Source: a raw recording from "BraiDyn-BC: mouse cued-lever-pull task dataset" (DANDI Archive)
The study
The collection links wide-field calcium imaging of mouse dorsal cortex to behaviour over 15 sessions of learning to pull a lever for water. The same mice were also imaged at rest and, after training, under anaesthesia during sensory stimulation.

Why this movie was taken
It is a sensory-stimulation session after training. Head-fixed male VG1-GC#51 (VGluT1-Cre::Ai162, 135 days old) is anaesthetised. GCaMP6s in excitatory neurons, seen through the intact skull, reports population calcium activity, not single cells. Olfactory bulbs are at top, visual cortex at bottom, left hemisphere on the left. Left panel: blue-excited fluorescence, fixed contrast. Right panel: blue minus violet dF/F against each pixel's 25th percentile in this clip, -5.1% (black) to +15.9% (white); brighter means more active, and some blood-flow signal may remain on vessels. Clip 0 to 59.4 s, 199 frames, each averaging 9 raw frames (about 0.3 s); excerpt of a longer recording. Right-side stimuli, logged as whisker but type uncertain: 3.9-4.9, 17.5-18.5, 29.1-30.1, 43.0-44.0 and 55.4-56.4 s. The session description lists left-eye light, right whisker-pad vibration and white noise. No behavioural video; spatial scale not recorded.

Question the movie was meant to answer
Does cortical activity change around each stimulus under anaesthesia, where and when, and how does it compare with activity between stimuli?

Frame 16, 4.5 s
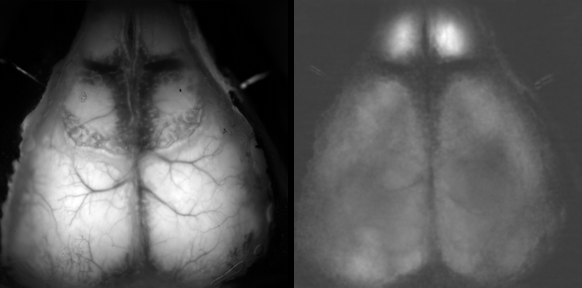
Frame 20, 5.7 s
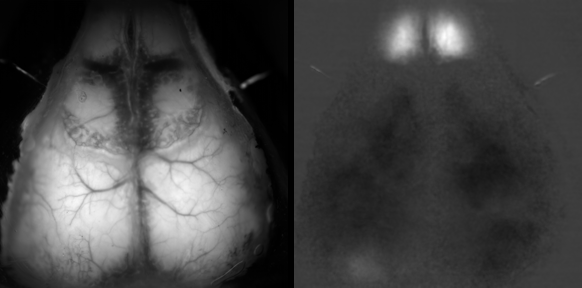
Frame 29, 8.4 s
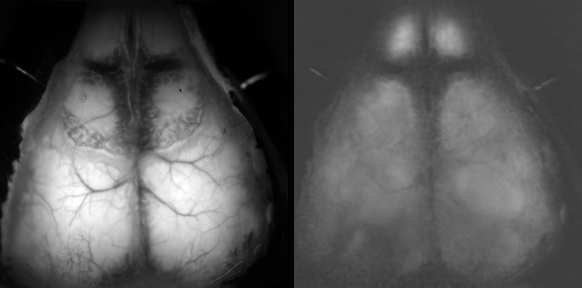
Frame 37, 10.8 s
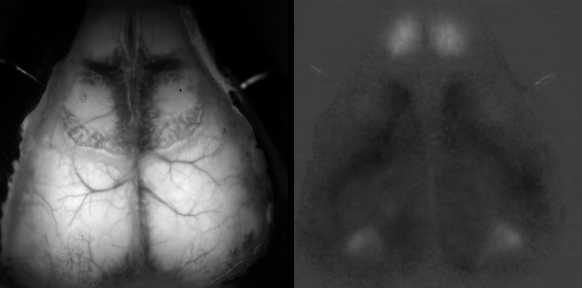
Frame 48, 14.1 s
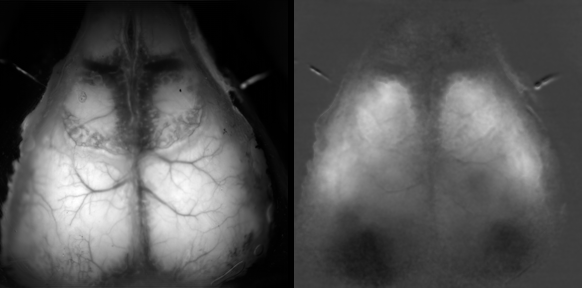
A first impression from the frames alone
Two-stage visual response: an early rise and a second rise 2.4 to 2.8 s after onset, despite the whisker label. The notes and frames show left visual cortex gaining near 4.5-4.8, 18.0-18.6, 29.7-30.3, 43.8-44.1 and 55.8-56.1 s. It then regrows near 6.3, 20.1, 31.8, 45.6 and 58.2 s, and left barrel cortex shows no distinct response. A right whisker stimulus should normally engage left barrel cortex (established). Inference: the effective input was visual, through a mislabelled stimulus or the right eye seeing a moving stimulator, and a thalamocortical or V1 circuit re-ignites about 1.4 to 1.8 s after offset. All stimuli last about 1 s, so onset-locked and offset-locked rebound cannot be separated. Five trials on a strong intrinsic rhythm leave some room for coincidence.

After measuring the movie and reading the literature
Visual cortex responds twice after "whisker" stimuli
In one anaesthetised mouse, all five one-second stimuli logged as whisker stimuli were followed by two bursts of activity in the visual cortex, about 0.8 and 2.7 seconds after onset, which looks more like a response to light than to touch, although what the stimulus was and what causes the second burst remain untested.

What could not be tested comes first. The raw trigger voltages, the rest of the session, the violet channel and stimuli of other durations are not available, so what the stimulus was and why the cortex fires twice are inferences.

What is seen: this anaesthetised cortex is swept by slow waves every few seconds. Against that background left visual cortex peaks twice after 5 of 5 stimuli, at 0.6-0.9 s and 2.4-2.9 s, the second rise being 4.0-7.4% dF/F. No circular shift of the stimulus times and no stimulus-free window reproduces the pair, and 9 of 10 spontaneous whole-cortex peaks are followed by decline. The windows were chosen after viewing, but 27 alternatives give the same result, with one weak trial in some. The late rise recurs in every trial in about a third of visual-region pixels and in no non-visual pixel even four times in five. Still, the rest of cortex also rose late in 2 of 5 trials. The first burst is stronger on the left, the second equal on both sides.

Could processing have made it? Averaging nine frames (0.3 s) cannot make peaks 2 s apart. The second rise is present in uncorrected blue fluorescence, so subtraction did not create it. Clipping affects a few frames' amplitude, not timing. The excerpt limits the sample to five trials.

What was the stimulus? Labelled left-eye flashes in two other mice lead in the opposite, right, visual cortex in 4 of 4 cases and have late activity in 4 of 4, with the same two-peak score positive in 3 of 4. Ours is the mirror image, as light to the right eye would give. There is no barrel asymmetry in 5 of 5, but that control detects only 1 of 4 labelled whisker stimuli, and two whisker trials elsewhere also score positive before regression. The stimulus spacing suggests a session with one stimulus type (inference). I put light at about 80%.

Mechanism is open: recurrence, thalamic rebound, light-off, or a slow-wave up state. Onset and offset locking cannot be separated.

The paper does not describe this in the passages read; its maps average 2 s from onset. The nearest known result is delayed V1 reactivation after brief flashes in awake mice (PMC4537103); secondary V1 responses in slow-wave anaesthesia are also known (PMC9722264). Left as new are the anaesthetic, the 1 s stimulus, the later time and the bilateral second stage, in one mouse. Practical use: treat this session's whisker label with caution.

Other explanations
1) Chance alignment with the intrinsic rhythm, about 5%. For: five trials, windows chosen after viewing, strong rhythm. Against: circular shifts, stimulus-free windows and state-matched peaks.
2) Real whisker vibration or air puff spreading to visual cortex under anaesthesia, about 12%. For: weak barrel control; 2 of 4 labelled whisker trials elsewhere have a raw two-peak visual score (1.6, 2.8); sound can drive V1 under deep isoflurane (PMC3504086). Against: after regression those two are 0.0 and 0.7, and no barrel lead in 5 of 5.
3) Right eye seeing the stimulator rather than the LED: counted under light, cannot be separated.
4) Light-off response as the second stage: about 30%, untestable because every stimulus lasts about 1 s. Peak is 1.4-1.9 s after offset.
5) Blood flow or light leak: under 5%. The second rise is also in uncorrected blue fluorescence (p=0.004) and background is steady. The violet channel could not be examined separately.

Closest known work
Nearest: PMC4537103 (opened), awake mouse V1: early response under 0.3 s and late one at 0.4-2 s after 17-50 ms flashes. Same: two-stage response in V1. Differs: awake, later response not evident for flashes over 200 ms. Left as new: a second peak at 2.4-2.9 s, under fentanyl/midazolam/medetomidine, after a 1 s stimulus (5 trials), bilateral although the first is left-dominant.
PMC5429040 (opened): same group, awake, late response lasting seconds. The 2016 companion PMC6705641 could not be opened.
PMC9722264 (opened): anaesthetised mice, flash-evoked slow waves, "secondary" V1 response, about 2 s refractory window. Same: slow-wave component. Differs: no V1-restricted second peak at 2-3 s in the passages read.
PMC3504086 (opened): second component at 130 ms under deep isoflurane.
PMC6086870 (opened): rebound after air puff in barrel cortex, far faster.

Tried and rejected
Measurements that went against the reading: the rest of cortex also rises late in 2 of 5 trials; early left visual lead exceeds background in only 1 of 5; second stage is not left-lateralised (p=0.49); right visual regressed score is 0.0 in trial 3; fixed two-peak score fails in 1 of 4 control flashes and raw score is positive in 2 of 4 whisker controls; the awake movie of the same mouse has spontaneous two-peak scores up to 10.9, so the shape alone is not diagnostic; barrel control detects 1 of 4 whisker stimuli; trial 5 falls to 0.1 with some windows; raw left and right barrel rise early.
Rejected: circular-shift p for left barrel (0.035) and global (0.02), whose scores are negative. Ten searches found no exact match, which does not prove absence.

